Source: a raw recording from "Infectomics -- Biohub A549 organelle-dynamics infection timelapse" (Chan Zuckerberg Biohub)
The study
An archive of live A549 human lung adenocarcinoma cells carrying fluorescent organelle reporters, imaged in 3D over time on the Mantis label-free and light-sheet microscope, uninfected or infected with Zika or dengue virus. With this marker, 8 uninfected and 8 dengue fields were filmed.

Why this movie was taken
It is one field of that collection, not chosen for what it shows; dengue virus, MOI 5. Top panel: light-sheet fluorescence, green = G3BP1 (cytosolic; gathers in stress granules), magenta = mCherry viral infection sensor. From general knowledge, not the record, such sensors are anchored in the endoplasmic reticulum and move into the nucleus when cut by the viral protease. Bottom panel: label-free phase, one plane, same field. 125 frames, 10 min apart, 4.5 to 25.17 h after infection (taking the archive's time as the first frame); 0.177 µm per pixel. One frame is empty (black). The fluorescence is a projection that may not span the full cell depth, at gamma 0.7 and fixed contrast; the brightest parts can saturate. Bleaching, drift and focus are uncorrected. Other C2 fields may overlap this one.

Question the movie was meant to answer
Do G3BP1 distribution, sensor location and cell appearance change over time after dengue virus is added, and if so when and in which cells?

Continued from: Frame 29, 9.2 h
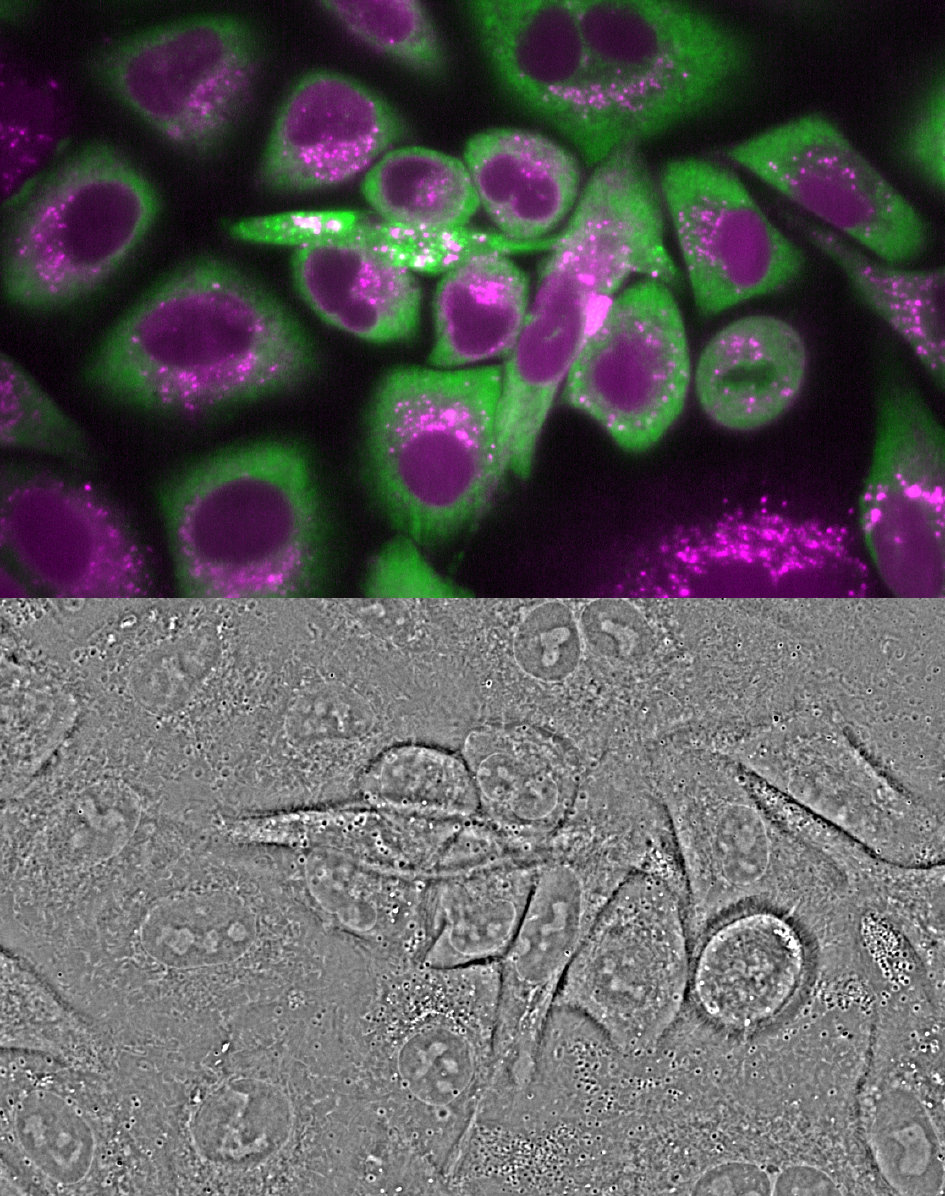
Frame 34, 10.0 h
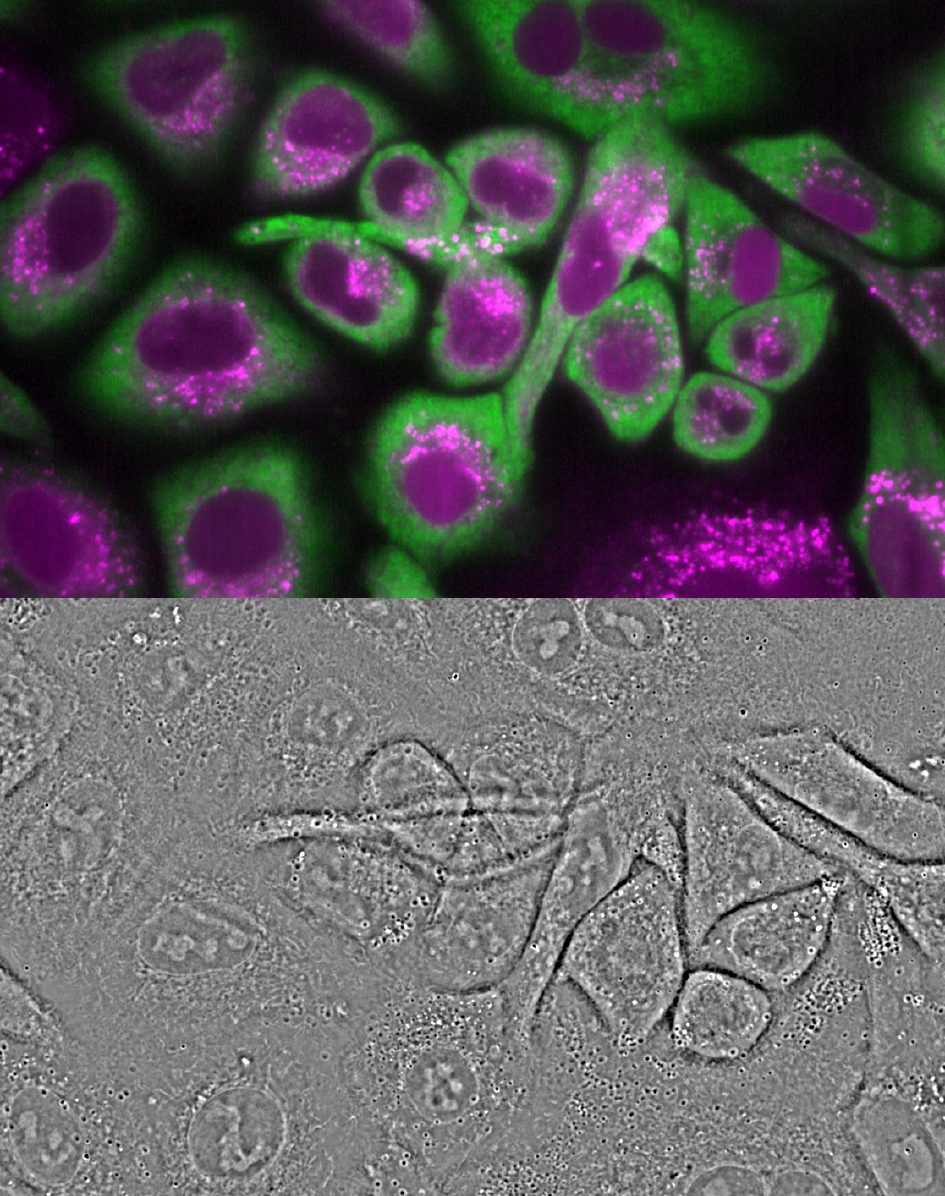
The lower-right cell completes division, so chromosome separation and cytokinesis still work nearly 10 h after dengue was added. It holds its metaphase plate at 9.3 h, and by 9.5 h has pinched into two blebbing halves, each with sensor puncta. Two smooth daughters are distinct by 9.7 h. By 10.0 h the upper daughter has spread into a wedge against its neighbour, while the lower stays rounder. Their small, indented nuclei exclude G3BP1 again, with puncta clustered in the indentations, probably vesicles around the centrosome.

In the elongated cell, the dense sensor patch loosens from about 9.7 h into a broad field of puncta beside the nucleus. This favours crowded vesicles or folded cytoplasm over a stable reporter aggregate.

The stretched cell thins and its G3BP1 signal dims while phase still shows it lying across the daughters, probably because it flattens or shifts in depth. Other cells keep diffuse G3BP1, so no stress granules are evident. Nuclear sensor has begun to climb in the large cell below the central daughters, to roughly one and a half times its level before 8 h, without a new division. This is a first, weak hint of cleavage; in other dengue-infected cells such a reporter starts to enter nuclei at about 8 h (PMC9640912).

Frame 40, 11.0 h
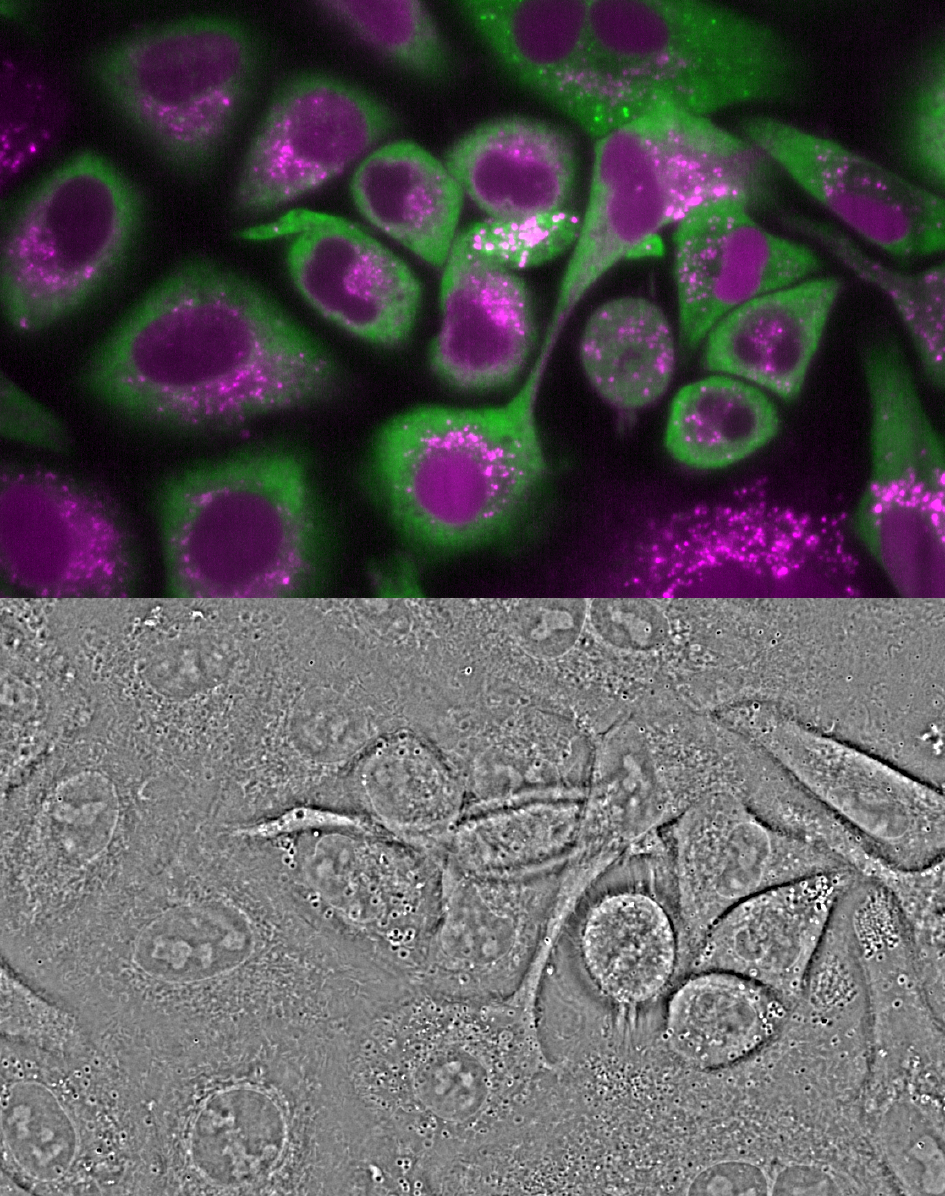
The binucleate cell at the upper edge has begun condensing G3BP1 into what are probably stress granules, the first in this field. Its G3BP1 was diffuse through 10.8 h, but by 11.0 h many small bright foci dot its cytoplasm, distinct from the sensor puncta. This speed fits G3BP1 phase-separating with mRNAs released from stalled ribosomes. In other infections, double-stranded viral RNA can trigger this through the kinase PKR. Here dengue is a possible cause: the cell's two nuclei, almost free of sensor until about 8.7 h, hold roughly twice as much by 11.0 h. The level is still low, so this is only a weak hint of cleavage, and neighbours with more nuclear sensor keep diffuse G3BP1. With only one frame, persistence is untested.

The cell beside the elongated one probably enters mitosis. It narrows by 10.7 h, then at 10.8 h rounds up and loses its nuclear boundary, later leaving retraction fibres. Its dimmer G3BP1 probably reflects rounding or depth, and no chromosome plate is clear.

The stretched cell gathers cytoplasm and sensor vesicles into a compact body. The elongated cell's tail thins to a thread.

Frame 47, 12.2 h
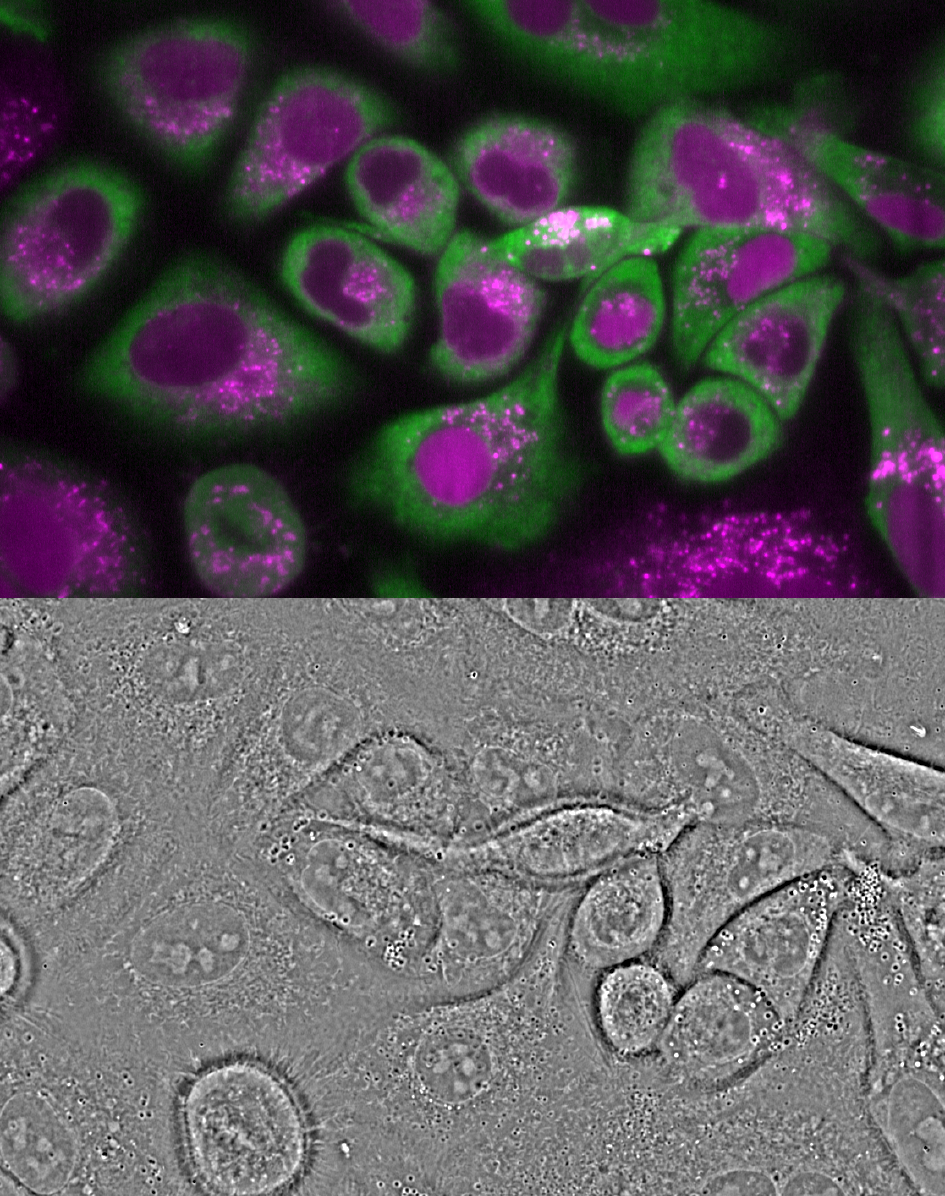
The binucleate upper cell dissolves its G3BP1 foci, so its stress response was brief. Small foci remain through 11.3 h, fade by about 11.5 h, and are gone by 11.8 h, leaving diffuse G3BP1. Reversal within an hour fits liquid-like stress granules whose mRNAs return to translation, though a focal shift could contribute. Viral suppression is possible too: nuclear sensor here stays low, but it holds above its level before 9 h and creeps up.

The rounded cell beside the elongated one was indeed mitotic: it furrows at 11.2 h and is two unequal daughters by 11.3 h. Their small nuclei regain sensor from 11.5 h, probably by reimport, and remain compact, so their brightness is weak evidence of cleavage. The large cell below the central daughters, by contrast, has not divided since 6.5 h, yet its nuclear sensor keeps rising and now stands above its neighbours'. The lower-left cell loses its nuclear sensor by 11.8 h, rounds by 12.0 h, and shows G3BP1-poor, probably chromosomal, regions by 12.2 h.

The elongated cell retracts its tail and broadens, its nucleus filling out. The stretched cell reconnects with its right-hand bead, and a G3BP1-poor area, probably its nucleus, appears beneath the vesicles.

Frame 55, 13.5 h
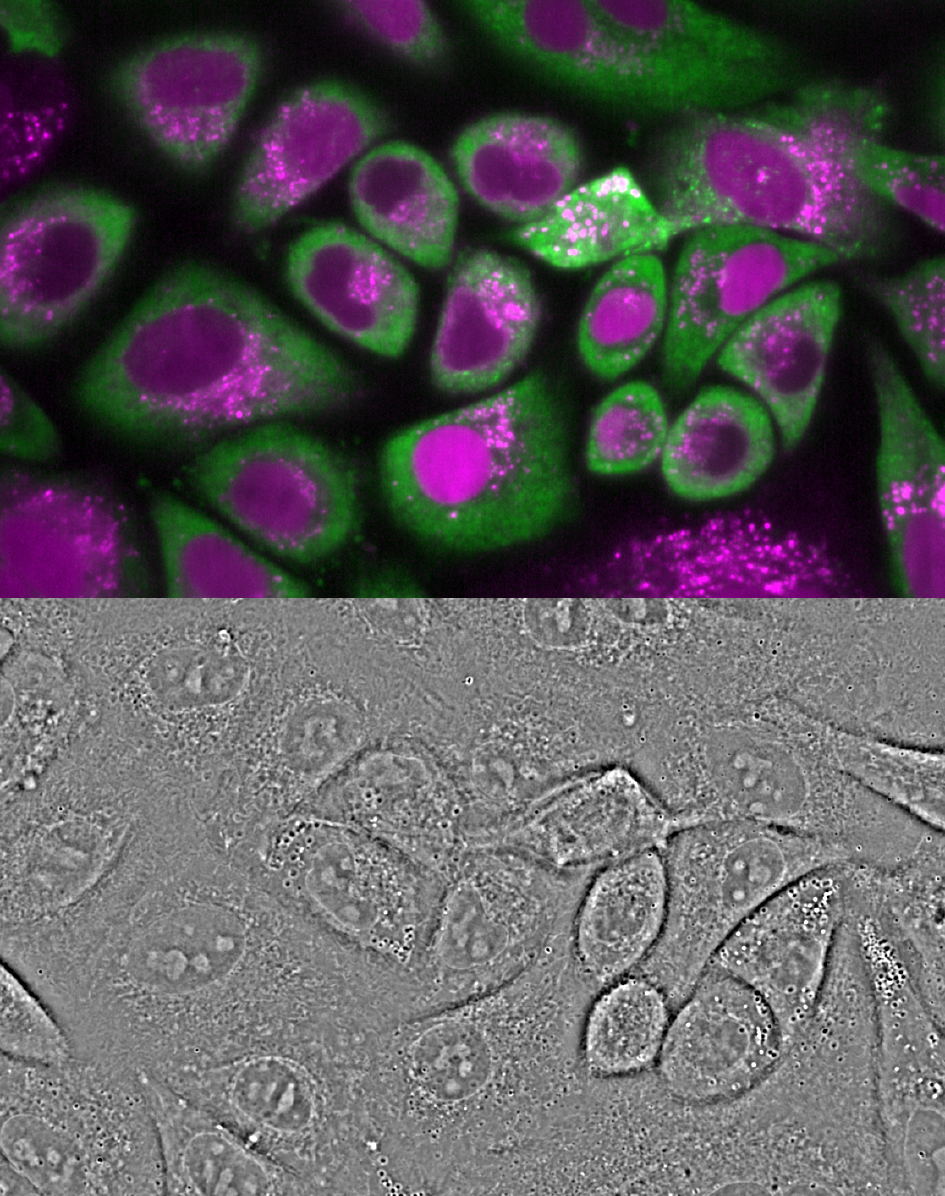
The large cell below the central daughters now gives this field's best hint of protease activity: its nuclear sensor, already above its neighbours' at 12.2 h, rises by about another half by 13.5 h as its upper tail retracts. It has not just divided, so mitotic reimport is unlikely. Cleaved reporter entering the nucleus is plausible, though retraction could thicken the cell and brighten the signal. The spread sensor-only cell at the lower left also brightens its nucleus, more gradually and without dividing. The small oval cell beside the stretched cell gains nuclear sensor too, less decisively because it is compact.

The lower-left cell finishes mitosis quickly, elongating with a ragged, blebbing outline at 12.3 h. By 12.5 h it is two daughters, which flatten with intact nuclei, so division still works.

The stretched cell withdraws its left process and becomes a compact polygon; its sensor vesicles scatter and obscure the probable nucleus. Its uneven G3BP1 probably reflects thickness and crowding. Fine G3BP1 specks in the formerly elongated cell, now broad and lying to its right, may be early stress granules at 13.5 h, but one frame cannot establish this.

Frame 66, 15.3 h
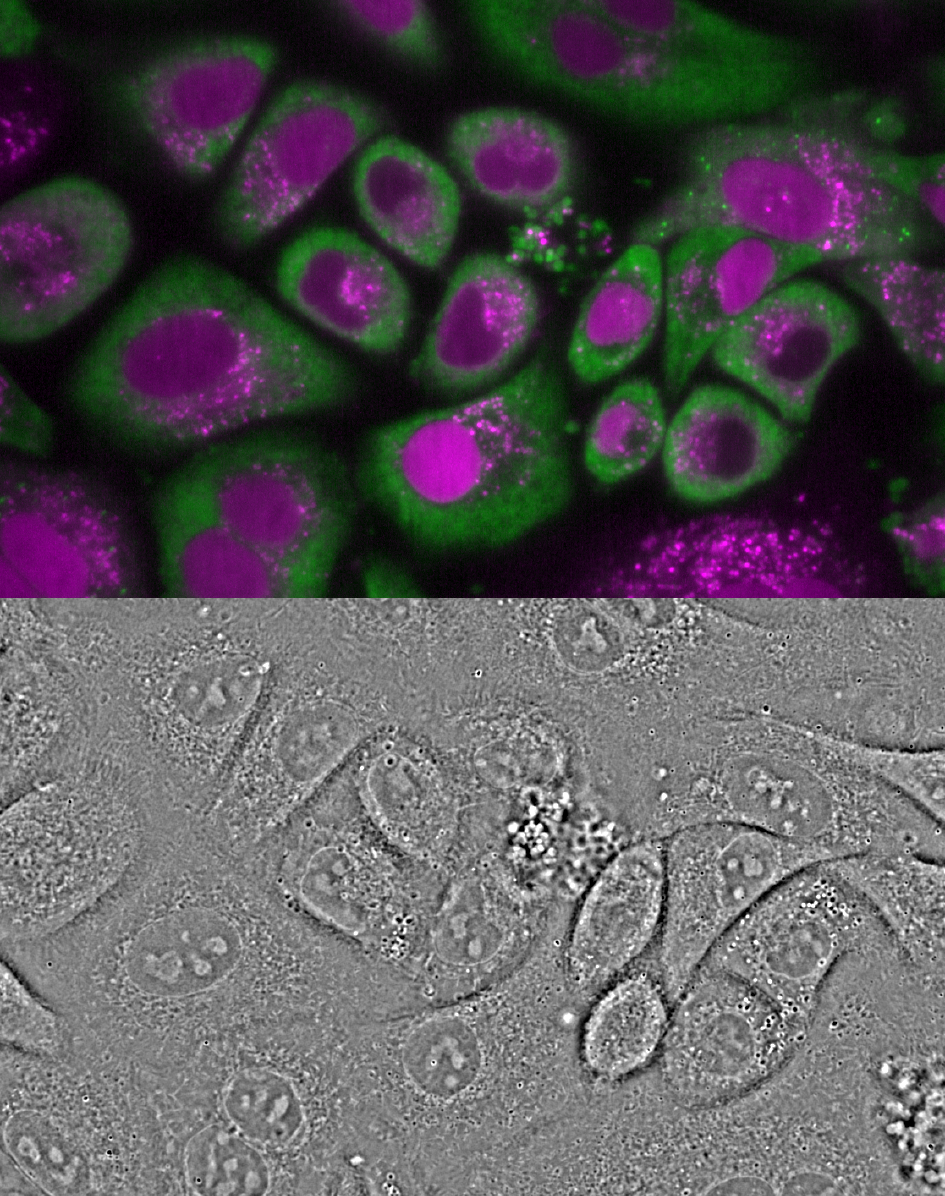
The stretched cell dies abruptly, probably by apoptosis. Still a compact polygon at 13.5 h, it has broken by 13.7 h into a cluster of phase-bright blebs, many G3BP1-filled and mixed with sensor puncta. A smooth, sensor-containing sphere beside it at 14.2 h is probably a nuclear remnant or large bleb. The narrow cell at the lower right keeps its shape through 15.0 h, then collapses into similar blebs by 15.2 h. Its nuclear sensor had risen about fourfold since 4.7 h, as protease cleavage would produce; the stretched cell's nucleus was hidden. Two deaths do not prove dengue killed them.

The lower-left pair born at 12.3–12.5 h becomes one cell again. A dark gap still separates the daughters at 14.3 h, but by 15.0 h G3BP1 is continuous between them, and at 15.3 h two nuclei share one cytoplasm with no boundary in phase. Abscission probably failed and the bridge reopened, though fusion or close overlap is possible.

The large cell below the central daughters keeps strong nuclear sensor, sustained but not clearly rising. The specks in the formerly elongated cell fade at 14.3 h, then persist from 14.7 h, favouring small stress granules. At the left edge, a cell loses its nuclear outline by 15.3 h, probably entering mitosis.

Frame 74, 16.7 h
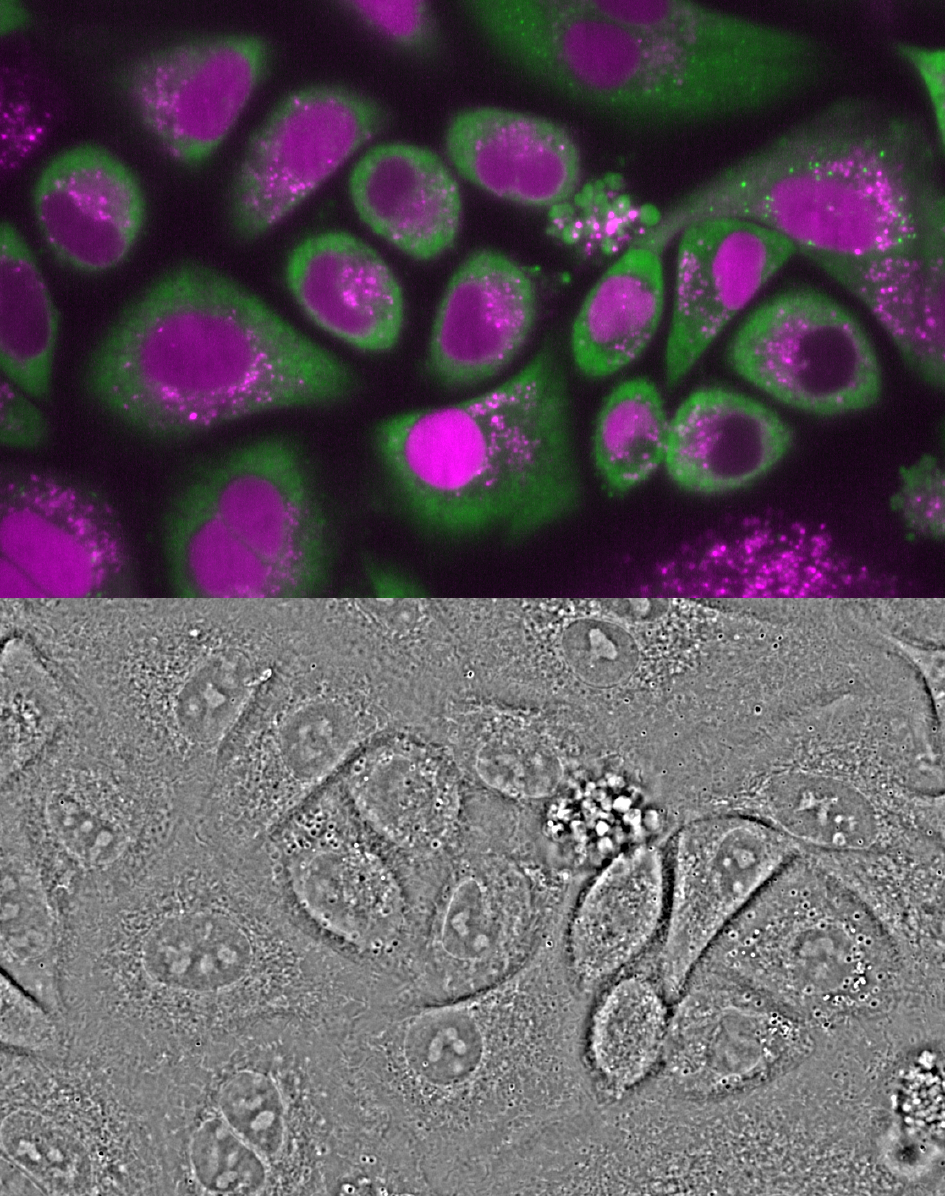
The left-edge cell divides, confirming its suspected mitosis and showing that spindle and cytokinesis machinery still works beyond 15 h. At 15.5 h a G3BP1-poor chromosome plate separates two sensor clusters; by 15.8 h there are two daughters. Their nuclei again hold sensor and exclude G3BP1 by 16.2 h, probably through reimport rather than cleavage, and both flatten. The re-joined lower-left cell keeps its two nuclei pressed together in one cytoplasm.

The large cell below the central daughters brightens its nuclear sensor again, but only back to about its level at 14–14.7 h. Fluorescence dips and recovers together across the field, in uninfected wells as well, and the sensor background steps up at 16.5 h. The change is therefore mostly optical: the cell holds its accumulated nuclear sensor, as expected after protease cleavage, with no clear new release. Dengue infection remains unproven.

The large cell on the right keeps discrete G3BP1 specks throughout, so persistent, small stress granules are plausible, although adherent debris remains possible.

The dead stretched cell's blebs thin out by 16.2 h, then reappear as a compact cluster with a sensor-rich core at 16.5 h. Its fragments probably shift in depth while membranes still retain both reporters.

